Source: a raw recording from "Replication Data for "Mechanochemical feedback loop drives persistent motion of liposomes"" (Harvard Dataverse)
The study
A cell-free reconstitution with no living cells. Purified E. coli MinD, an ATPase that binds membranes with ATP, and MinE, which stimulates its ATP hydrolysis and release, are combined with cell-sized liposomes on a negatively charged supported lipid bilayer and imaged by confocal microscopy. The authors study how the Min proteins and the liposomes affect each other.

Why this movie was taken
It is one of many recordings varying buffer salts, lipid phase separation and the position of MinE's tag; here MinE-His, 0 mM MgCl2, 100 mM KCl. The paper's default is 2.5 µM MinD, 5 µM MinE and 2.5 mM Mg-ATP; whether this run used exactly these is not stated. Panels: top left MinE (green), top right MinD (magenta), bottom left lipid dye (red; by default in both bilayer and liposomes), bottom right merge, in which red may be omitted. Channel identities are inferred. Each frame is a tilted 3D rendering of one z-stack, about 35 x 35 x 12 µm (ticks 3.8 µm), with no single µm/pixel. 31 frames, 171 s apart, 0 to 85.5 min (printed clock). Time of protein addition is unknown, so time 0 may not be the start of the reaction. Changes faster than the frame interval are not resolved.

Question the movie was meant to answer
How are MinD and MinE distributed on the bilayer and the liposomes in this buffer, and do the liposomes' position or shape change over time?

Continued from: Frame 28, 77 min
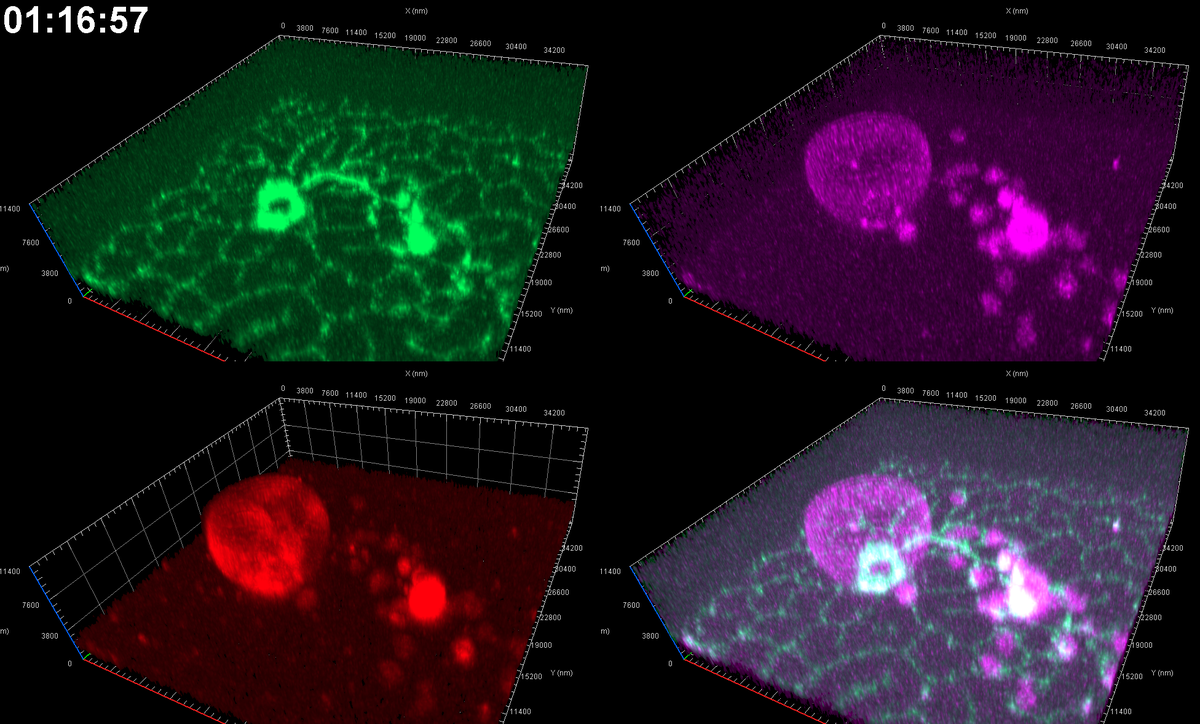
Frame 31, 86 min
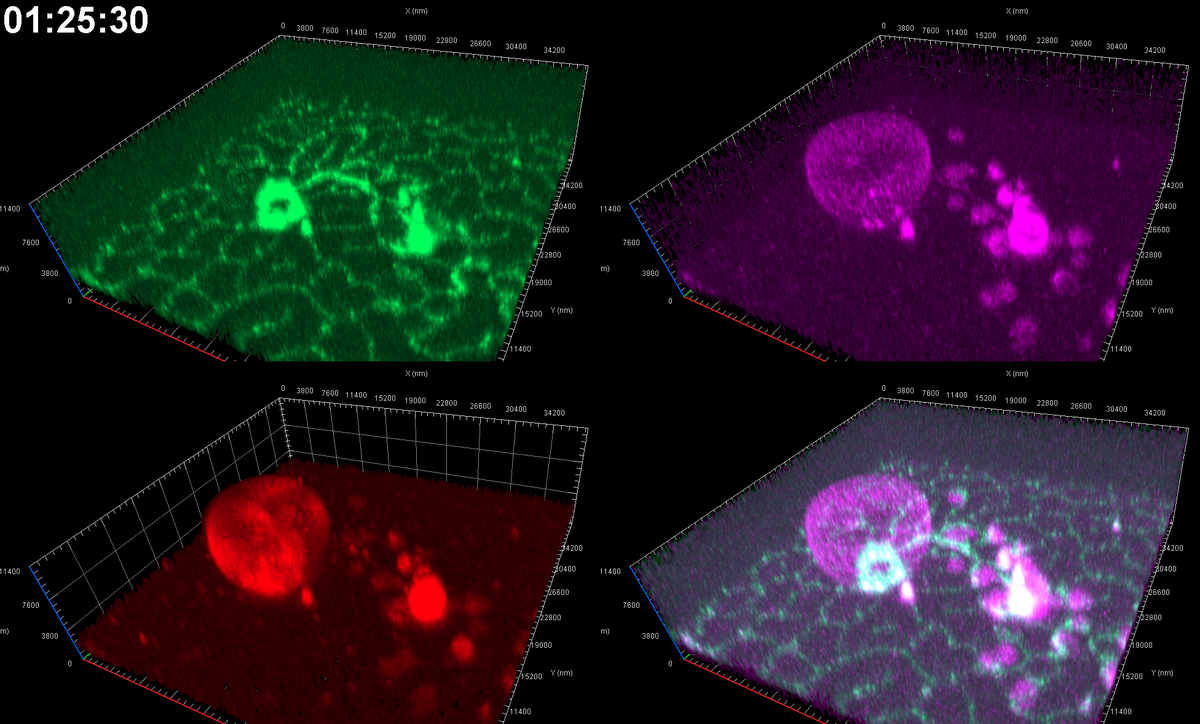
The liposome has essentially stopped, and its MinE ring holds, with only a slight narrowing of the opening. Because the mesh still bends and rejoins around it, the system probably remains active rather than exhausted, with the liposome held in a stable contact or no longer feeling a net imbalance.

The clearest change is in a small vesicle at the liposome's edge. It starts diffuse, is more compact and brighter in lipid dye by 83 min, and by 86 min is a narrow body with a distinct MinE spot beside the ring. It probably settled or collapsed onto the MinE-bearing line there. MinDE could have promoted this by adhesion or constriction, but MinE appears mainly after compaction begins, so denser membrane may simply have offered more binding sites.

Across the movie, MinE concentrates in the mesh and at liposome contacts, while MinD signal also covers the dome. The liposome moves and changes shape, then settles; without an ATP-free or protein-free control, Min-driven propulsion remains unproven.

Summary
MinD binds anionic membrane with ATP and recruits MinE, which stimulates hydrolysis and MinD release. This known cycle can sustain patterns while individual proteins turn over. Here MinE already formed a mesh on the bilayer at 0 min, and the mesh persisted to 86 min with slow bending and rejoining of lines. A pear-shaped liposome, with MinE at its base and along attached lipid, rounded up and moved away from neighbouring small vesicles until about 23 min, at first about 0.6 and then 0.3–0.4 µm per minute. A broad pedestal rich in lipid dye and MinD signal formed by 14 min, then shrank to a rear foot and a tapered tail. The liposome turned sideways after 23 min, slowed around 31–37 min as the tail disappeared, sped up again, and stopped at about 51 min. MinE lay mostly on the trailing side, including after the turn, passing from loop to arch, hooked band and separate arms. It closed into a ring at 60–66 min, after the halt, and the ring then tightened and persisted with beads of MinD signal. MinDE may control adhesion or curvature there, but causality is untested.

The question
Partly answered. Distribution: MinE occupies a quasi-stationary bilayer mesh and concentrates at the liposome's base or trailing edge and at small vesicles, with little on the upper wall (0, 14, 43, 66 and 86 min). MinD signal covers the liposome's outer surface and small vesicles without a clear matching mesh. It is not mainly lipid-dye crosstalk, because it lacks the lipid-bright internal folds at 43–54 min and is strong in objects without dye at 74 min; display scaling still hides any weak bilayer pattern. Position and shape: both clearly change. The liposome ends about 11 µm from where it started while much of the mesh stays in place, excluding simple sample drift, and goes from pear-shaped to pedestal-based (14 min) to rounded (66–86 min). The movie does not show that Min activity drives this; flow and lipid relaxation remain possible, and no control is included. MinDE oscillations do promote vesicle spreading by adhesion in a related system, including without added MgCl2 at 100 mM KCl (PMC7986748), so an adhesion mechanism is plausible.

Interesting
1. MinE stays behind the liposome even when the liposome changes course, and forms a ring, 4–5 µm across and much narrower than the liposome, only after movement ends. Trailing MinE could push or release the liposome, and a closed ring could mean the forces are balanced; or MinE may simply follow the contact. The order is clear, the role is a guess, and one viewing angle leaves the height of the trailing band uncertain. Interference-reflection imaging would map contact, and washing out ATP or MinE would test dependence.

2. MinE leaves a record of the liposome's path: a strand outlasts the lipid tail, and fine lines fan across the vacated side by 54–66 min. In another recording in this buffer similar lines lie on thin lipid tethers, so left-behind lipid is a strong candidate; altered protein supply is another. I am fairly confident of the pattern, not its cause. Photobleaching MinE would test turnover, and a differently dyed liposome would test lipid transfer.

3. The liposome moves while its MinE-rich foot stays behind at 23–31 min. It slows as the tail is stretched and roughly doubles its speed in the 10–15 min after the tail goes, with no sudden jump. The tail may therefore have been a modest brake, alongside drag or distributed adhesion. Confidence is low to moderate in one liposome. Cutting tails by laser and tracking tracer beads would separate tension from flow.

